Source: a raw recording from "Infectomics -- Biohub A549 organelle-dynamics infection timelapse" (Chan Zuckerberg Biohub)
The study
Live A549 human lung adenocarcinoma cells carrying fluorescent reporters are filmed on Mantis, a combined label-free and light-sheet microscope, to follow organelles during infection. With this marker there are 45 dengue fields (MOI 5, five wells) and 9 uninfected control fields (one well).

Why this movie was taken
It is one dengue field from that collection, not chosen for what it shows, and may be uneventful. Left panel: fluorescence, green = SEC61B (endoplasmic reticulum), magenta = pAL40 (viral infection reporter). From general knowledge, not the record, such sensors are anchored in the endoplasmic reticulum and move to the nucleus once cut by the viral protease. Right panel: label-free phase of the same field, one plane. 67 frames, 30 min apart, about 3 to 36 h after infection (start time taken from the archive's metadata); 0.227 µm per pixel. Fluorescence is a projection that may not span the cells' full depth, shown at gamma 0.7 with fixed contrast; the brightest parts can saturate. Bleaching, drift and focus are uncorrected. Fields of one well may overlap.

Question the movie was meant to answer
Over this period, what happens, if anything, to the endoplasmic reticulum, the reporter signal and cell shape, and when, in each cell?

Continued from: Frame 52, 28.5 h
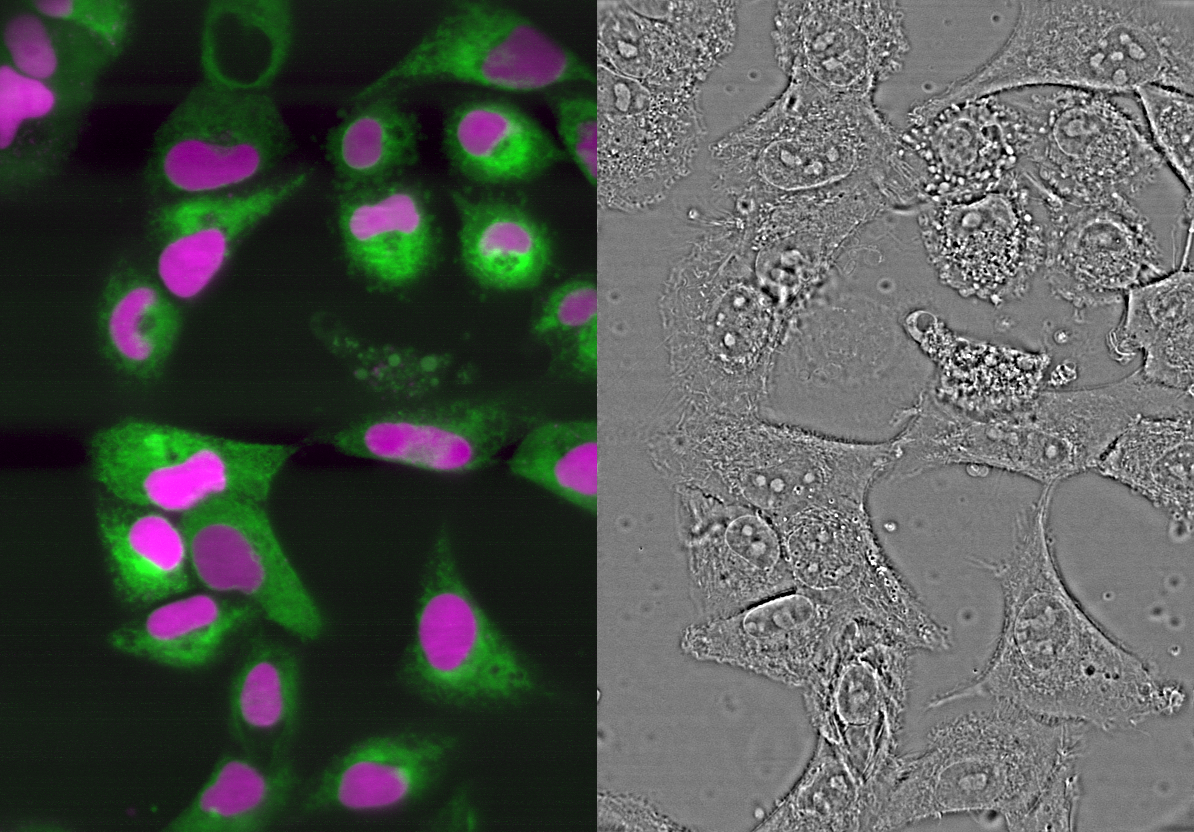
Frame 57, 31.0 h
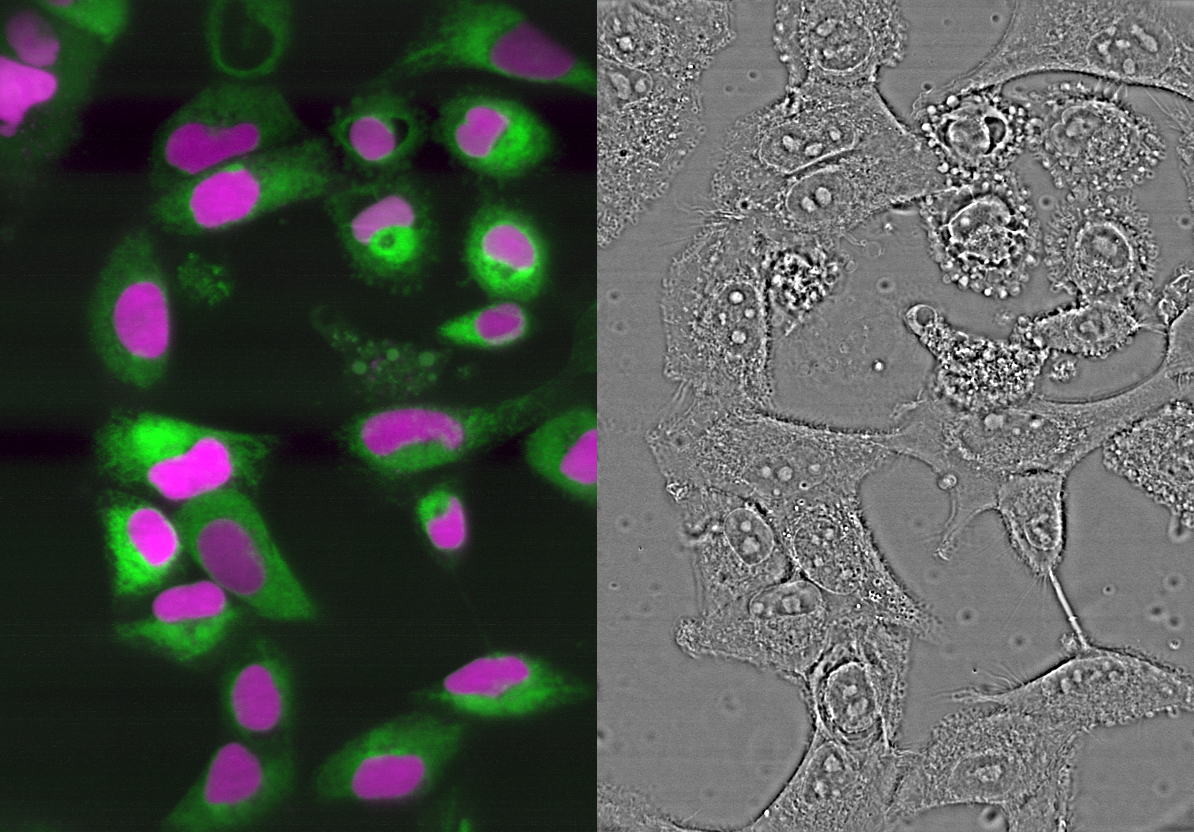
The spread cell at lower right, the one whose nucleus stayed dim until about 13 h, divides despite strong nuclear reporter, so probable protease activity still does not block mitosis this late. It rounds on retraction fibres at 29.5 h, with reporter dispersed and ER ringing the chromosome region, and is two cells with refilled nuclei by 30.0 h. They migrate apart but stay joined by a thin strand, probably an unsevered cytokinetic bridge. By 31.0 h ER caps one side of the upper daughter's nucleus and indents it.

ER clustering keeps changing: the left cluster's crescent nucleus fills out to an oval as its ER evens by 30.5 h, while the upper lower-left cell regathers its dense mass from about 29.0 h. That cell's sibling blebs again at 30.0 to 30.5 h and smooths by 31.0 h.

The divided-nucleus cell's daughters look more abnormal. The upper forms a large, SEC61B-free vacuole from 29.0 h that persists, unlike the earlier transient ones; the lower becomes vacuolated, its nucleus pressed into a bar at 29.5 to 30.0 h, and condenses its ER into a ring around a dark centre. Both keep nuclear reporter and blebs, suggesting stress, but neither has ruptured.

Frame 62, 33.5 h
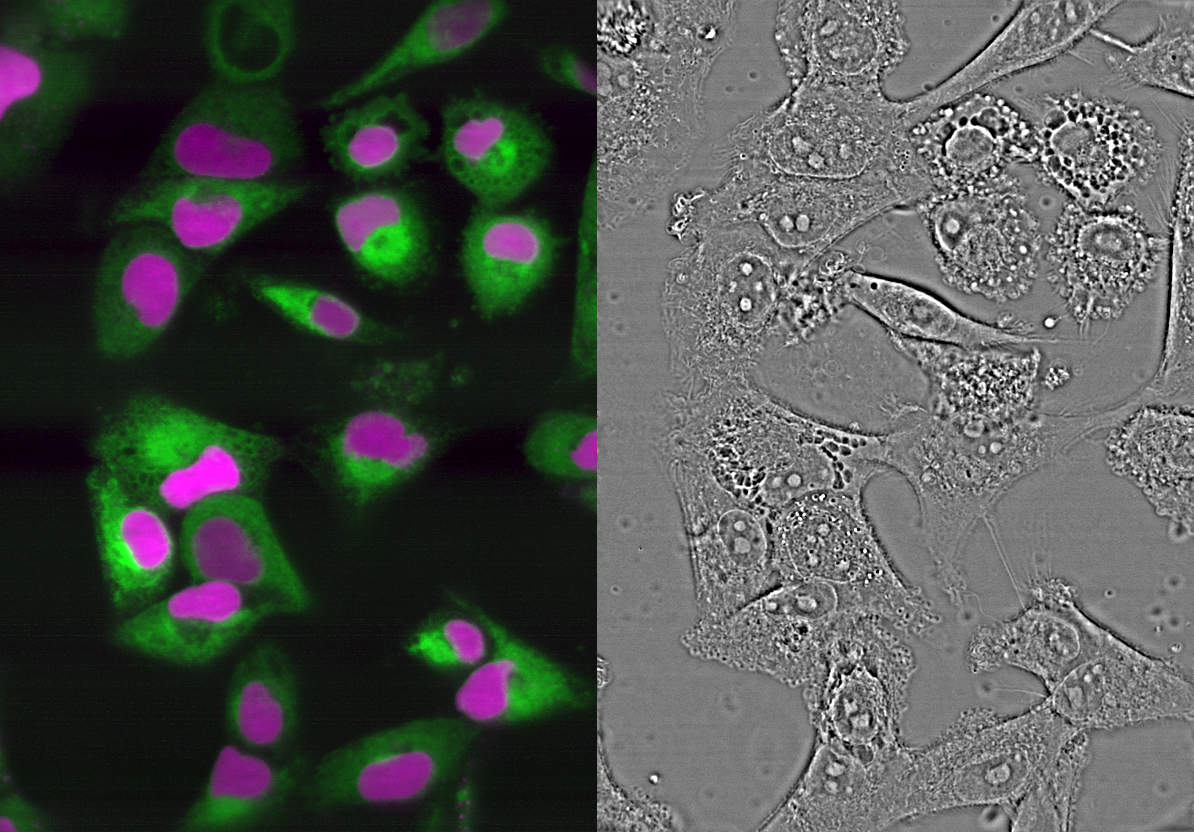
Conspicuous vacuoles appear in two more cells with nuclear reporter. In the upper lower-left cell they emerge at 33.0 h and crowd the cytoplasm by 33.5 h; in the upper-right daughter pair's upper cell they build from about 32.5 h. SEC61B surrounds dark holes, which fits both swollen ER and endocytic vacuoles squeezing ER between them. Uninfected fields at these hours show no such crowded vacuoles and other infected wells do, so infection stress is likely. Of the divided-nucleus cell's daughters, the upper now holds several vacuoles instead of one large one, while the lower flattens and its ER ring fills in, so its stress partly eases.

Dense ER moves with cell polarity. The small daughter at lower right returns along its strand to its sibling by 33.0 h, its ER switching from above the nucleus to below it, the new leading side, by 32.0 h. Centrosome-linked ER fits, but viral ER compartments also move in other work (PMC10754076).

A small reporter-positive cell from the right crawls over the dead central cell by 32.0 h and on toward the left cluster, so infected-looking cells stay motile. The top-right cell rounds by 32.5 h and is two cells joined by a bridge at 33.0 h.

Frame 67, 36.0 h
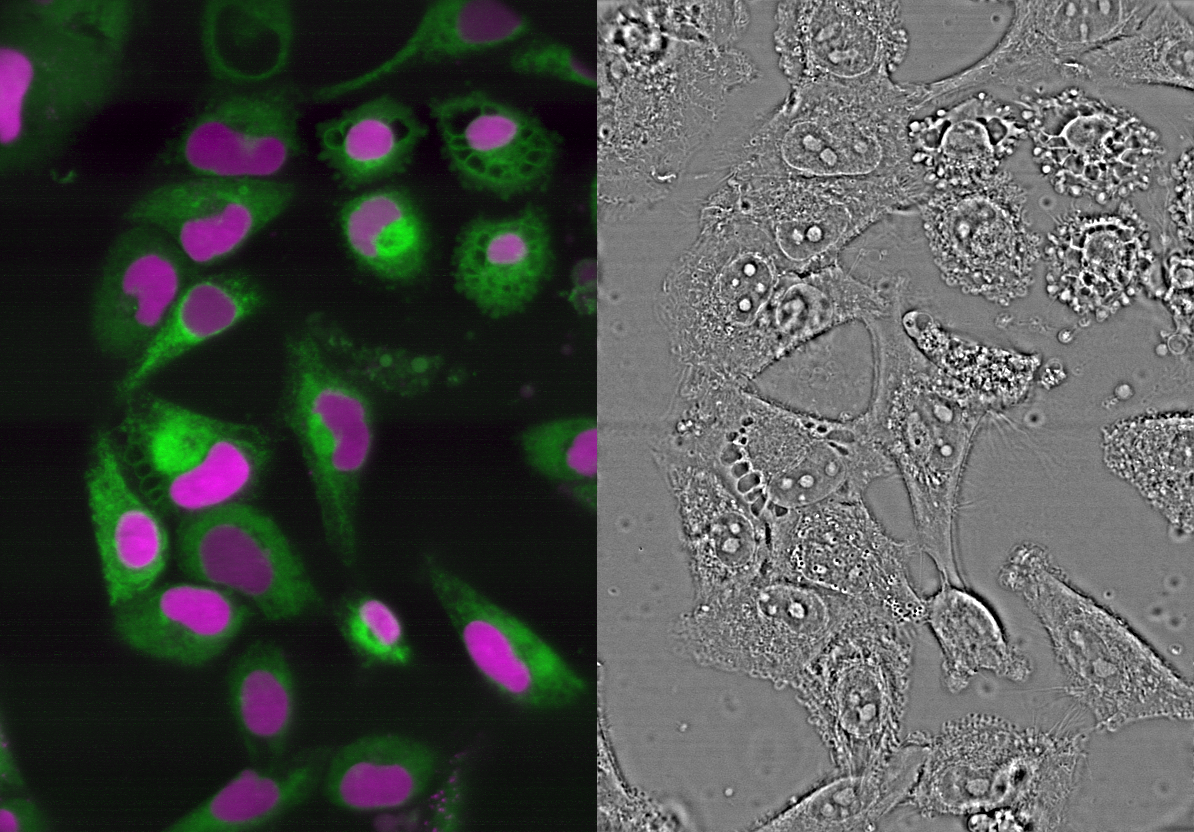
Vacuolation becomes the main late change, but its course differs between cells. In the upper lower-left cell, small vacuoles give way to fewer, larger ones by 34.5 to 35.0 h, probably by fusion or swelling, then mostly clear by 36.0 h, leaving a row along one side. Its dense ER ball and bright nuclear reporter persist. In the upper-right pair, the upper cell's ER mass opens into a coarse web from 35.0 h. The lower cell, already vacuolated in phase from 34.0 h, follows by 35.5 to 36.0 h as its visible nuclear area falls from about 73 to 40 square micrometres. Both retain nuclear reporter, so they look stressed but unlysed. Because SEC61B marks membrane, endocytic vacuoles and swollen ER remain indistinguishable.

The middle cell below the debris stretches out, and its bilobed nucleus becomes one bean by 35.5 h. The small lower-right daughter crawls away from its sibling, ER largely leading until 35.5 h.

Uninfected fields show neither rising nuclear reporter, crowded vacuoles nor such compact ER, so infection is well supported. Still, the ER response is uneven between cells, and no cell with a bright nucleus is clearly seen to die by 36 h.

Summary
A549 cells translate dengue's polyprotein at the ER, and the viral protease probably frees pAL40 to enter the nucleus. At 3 h nuclei hold only faint reporter, as in uninfected fields. From about 7.5 h it moves from cytoplasm to nucleus with onsets staggered by hours: about 7.5 h in the lower cell of the bright lower pair, 9 h in the rightmost lower cell, 11.5 h in the upper pair and 13 h in the dim lower cell, which brightens until about 19.5 h. Strong signal does not stop division: cells disperse the soluble reporter at mitosis, reimport it within about an hour, and still divide around 30 and 33 h.

From about 15 h dense ER gathers beside indented nuclei in many cells. These masses can spread, reform and move, yet they become commoner here and not in uninfected fields, which fits the perinuclear ER concentration described for flaviviruses (PMC10754076). Two cells collapse at 18.5 and 21 h, then lyse at about 21-21.5 and 25.5-26 h. Blebbing in other cells reverses. Vacuoles appear transiently at about 26.5 h, then more conspicuously from about 29 h, and several living cells remain vacuolated at 36 h.

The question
The movie answers most of it when set beside uninfected fields. Nuclear reporter rises in nearly every cell that carries sensor between about 7.5 and 19.5 h (compare 3.0, 13.5 and 20.0 h), while uninfected nuclei stay dim through 36 h, so leakage or rising expression alone is unlikely. The top cell and the left cell that dies at 21 h show no reporter in any compartment, so their infection cannot be read. ER changes are compact perinuclear masses from about 15 h (20.0, 27.0 h), some reversible and one lasting through mitosis, and late webs around vacuoles (36.0 h). Shape changes include mitotic rounding, migration, reversible blebbing and two deaths. Nothing labels viral protein, the uninfected fields come from one well, and cells entering from outside have unknown onsets.

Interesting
1. Neither death can be scored against protease activity by brightness. The central cell's nuclear reporter roughly tripled before it died, so it was probably infected but held little sensor; the left cell apparently held none. Strongly positive cells survive to 36 h, so death does not simply follow bright signal. Confidence is low with two cells. Normalising nuclear reporter to total sensor, a caspase marker and control death rates would test this.

2. Late crowded vacuoles occur here and in two other infected wells but not in three uninfected fields, so infection probably drives them. Here they are conspicuous in descendants of the upper pair and, probably, of the lower-left pair, all bright in SEC61B at 3 h; overexpression may sensitise cells. The link to infection is moderately secure, their origin unknown. Compare SEC61B levels across infected lineages, and use dextran uptake plus a lumenal ER marker to separate endocytic vacuoles from swollen ER.

3. Dense ER can persist through mitosis and pass mostly to one daughter, as at 24 h in the divided-nucleus cell. If it is a viral compartment, unequal inheritance could give sisters different viral loads. The unequal split is fairly secure, but viral content is a guess. Lineage tracking with dsRNA or NS3 staining and electron microscopy would test it.

